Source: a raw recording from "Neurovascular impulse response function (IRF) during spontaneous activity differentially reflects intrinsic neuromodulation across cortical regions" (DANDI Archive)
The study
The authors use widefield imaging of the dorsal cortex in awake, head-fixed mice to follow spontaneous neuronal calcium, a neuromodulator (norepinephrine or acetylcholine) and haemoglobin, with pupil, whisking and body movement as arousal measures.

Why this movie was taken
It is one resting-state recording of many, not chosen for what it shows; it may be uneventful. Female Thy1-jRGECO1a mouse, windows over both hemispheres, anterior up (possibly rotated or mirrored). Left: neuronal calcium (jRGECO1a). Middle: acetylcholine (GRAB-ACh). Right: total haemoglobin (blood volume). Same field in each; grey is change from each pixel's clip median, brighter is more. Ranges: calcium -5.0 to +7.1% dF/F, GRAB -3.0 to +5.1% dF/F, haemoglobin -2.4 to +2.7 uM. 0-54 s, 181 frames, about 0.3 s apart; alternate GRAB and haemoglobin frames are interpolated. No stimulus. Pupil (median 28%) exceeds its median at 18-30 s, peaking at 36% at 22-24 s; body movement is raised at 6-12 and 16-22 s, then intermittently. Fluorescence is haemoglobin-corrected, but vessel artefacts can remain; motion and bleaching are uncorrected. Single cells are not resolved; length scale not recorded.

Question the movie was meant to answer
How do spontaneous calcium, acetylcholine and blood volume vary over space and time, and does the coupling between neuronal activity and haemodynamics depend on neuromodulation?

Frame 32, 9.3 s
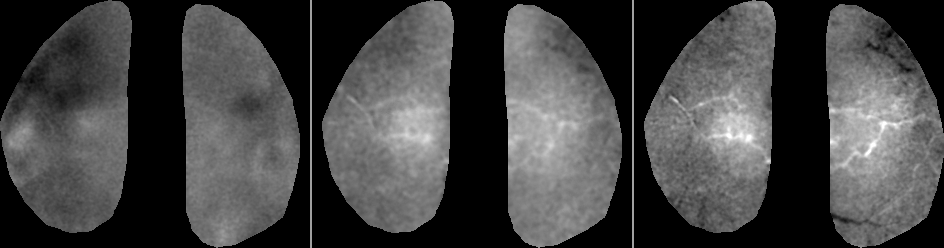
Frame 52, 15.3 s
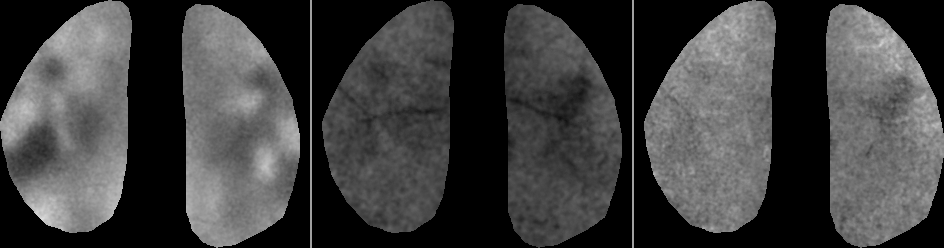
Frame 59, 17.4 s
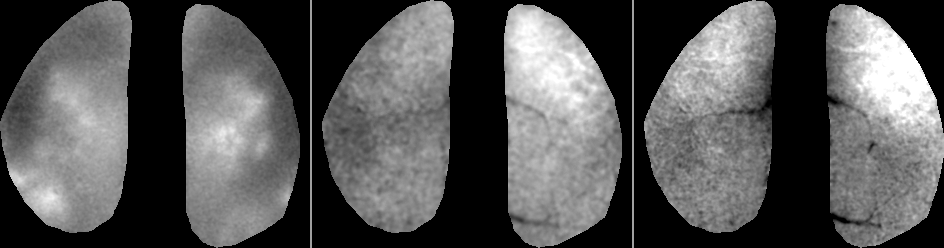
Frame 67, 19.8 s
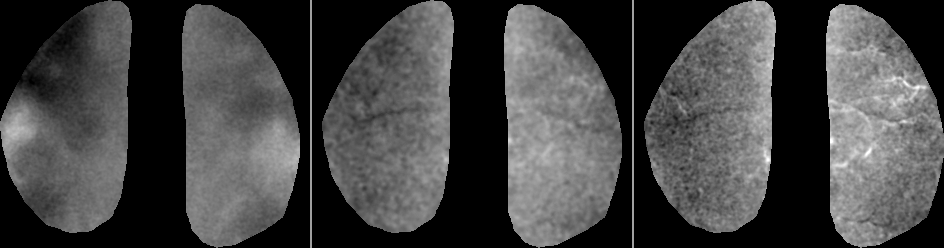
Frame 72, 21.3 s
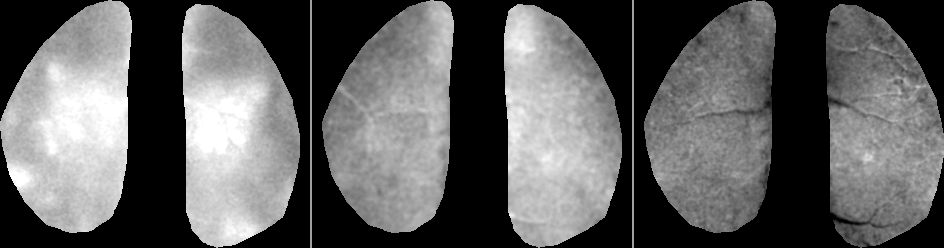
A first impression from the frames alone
A stereotyped, lateralised after-state follows medial bursts: frontolateral silence with a surviving lateral focus behind it. The same pattern returns at 9.3, 19.8, 32.4, 37.2 and 46.8 s. Frontolateral neurons fall far below their median while a compact lateral somatosensory patch just behind stays or becomes active. Each time the trough is deeper in the same hemisphere, and each comes about 1.2-1.5 s after a bilateral medial burst (7.8, 18.3, 31.2, 35.7, 45.6 s). The notes describe these one by one but do not unite them. A fixed latency and side would suggest a post-movement inhibitory or rebound state rather than random flicker. It is not obligatory: 40.2 s was followed by an anterolateral burst, 21.3 s by a dip mainly on the other side, and a similar pattern at 30.6 s came just before a burst.

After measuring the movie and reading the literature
Left frontal dip after midline bursts, one mouse
In one 54-second recording, 8 of 10 bursts of activity near the brain's midline were followed 1.2-1.5 seconds later by a brief dip in the left frontal side cortex, but the dip looks like ordinary resting fluctuation, its fixed timing failed in a second recording of the same mouse (3 of 9), and neither timing nor side appeared in two other mice (0 of 14).

First, what failed. The proposed fixed latency did not repeat in the same mouse's other clip (3 of 9 bursts, chance 32%) or in two other bilateral mice (0/8, 0/6). Side did not carry over to those mice either. In the main clip, dropping one event raises the left residual from p=0.006 to 0.075. Alignment to movement offset could not be run, because movement is given in 2-s bins.

What is seen: at all five named frames left frontolateral calcium is 2.8-4.2% below its median and lower than the right. Chosen by rule, 8 of 10 burst peaks are followed at 1.2-1.5 s by a left value below -2%, against 34% at random. Non-burst moments with the same medial and whole-cortex fall show no dip (left -1.30 vs +0.06, lower in 8/10; right -0.52 vs +0.22, 9/10). So a post-burst dip exists in this clip, on both sides. Left dominance is unstable: 7/10 or 5/10 by raw window, 6/10 or 8/10 by residual. In the second clip, a left-weighted dip at burst end does appear (7/9).

The 'after-state' is not special. Post-burst troughs are as deep as other troughs (p=0.84) with the same map (r=0.82). The lateral focus does not activate: its maximum sits between the 18th and 65th percentile. By eye, similar sparing appears in troughs of all four bilateral clips, consistent with weakly coupled neighbouring modules.

The likeliest account (about 50%) is resumption of ordinary resting fluctuation. Fast frontal fluctuation is halved during bursts in the main clip and reduced in rec_16137729, but not in the same mouse's second clip nor significantly in rec_16137725. PMC10592480 describes this region losing variance in locomotion and regaining it after offset. It also says those fluctuations vanish in trial averages; a downward average is what remains new, in one mouse and 19 events. Cause is untested: bursts match movement moderately in the main clip (r=0.67) and hardly in others (0.05-0.30). Inhibition cannot be inferred from fluorescence.

Could processing produce it? Subtracting a clip median cannot create timing, though it sets what counts as 'below'. Calcium kept at every third 10 Hz frame can alias faster fluctuation and blurs latency by 0.3 s. A 54-s excerpt gives few events, and shift tests resolve only about 0.006. Widefield pixels mix depths and cells; motion is uncorrected. Haemoglobin differences between sides do not track the effect.

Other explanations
(1) Fixed-latency, lateralised post-movement inhibition or rebound. For: 8/10 in the main clip, above matched controls. Against: 3/9, 0/8, 0/6 elsewhere; ordinary depth and map; loses significance with one event left out. About 10%. Inhibition cannot be read from dF/F.
(2) Global or arousal decline after a peak. For: explains the right at peak +1.2-1.5 s (residual p=0.43); ACh falls too. Against: left residual -0.80, and matched non-burst falls show no such dip on either side in the main clip. About 15%.
(3) Selection from frequent troughs. For: 22 left troughs in 54 s and 34% chance hits; explains the lateral focus and 5/5 side. Against: rule-based 8/10. With fragile p values and several windows tried, about 15%.
(4) Artefact of optics, motion or processing. L-R calcium does not track L-R haemoglobin (r=0.00, -0.04) and the patch is broad, not vessel-shaped, but motion was neither corrected nor measured. About 10%.
(5) Unequal signal size between windows or expression: left SD larger in both clips of this mouse; a contributor to side, not weighted separately.

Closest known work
PMC10592480 (passages opened), nearest known; widefield Thy1-jRGECO1a, awake. Same: anterior lateral frontal cortex has high resting variance that drops in locomotion and increases after offset; lateral somatosensory cortex is another strong resting fluctuator. Differs: locomotion bouts, bilateral symmetry at rest, and fluctuations stated to be undetectable in trial averages. Left as new: a downward, left-weighted average after bursts in one mouse.
PMC10120783 (opened), widefield Thy1-GCaMP6f. Same: cortex in the 3 s after locomotion; lateral M1 decreases after motorised walking. Differs: spontaneous stopping gave an anterior M2 increase; no hemispheric effect in the passages read.
PMC10238096, PMC11136495 (not opened, abstracts): arousal and movement transitions; leads only.

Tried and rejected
Not possible here: alignment to movement offset (2-s bins), relation to limb or whisker side (not recorded), 10 Hz timing. Run: peak versus burst-end alignment; raw, z-scored and regressed signals; four ROIs by four rules; leave-one-out, matched non-burst falls, suppression test, movement-bin check and one-hemisphere movies. Correction: shift p values printed as 0 are limited by about 161 distinct shifts to roughly 0.006, and a few shifts could also wrap around the clip. Lateral-box maximum at post-burst troughs 1.43 vs 2.54 in all frames and 0.64 in other troughs: relative sparing, no rise. Left lead at 0.3 s (0.08, 0.23) not tested. Literature: checks.

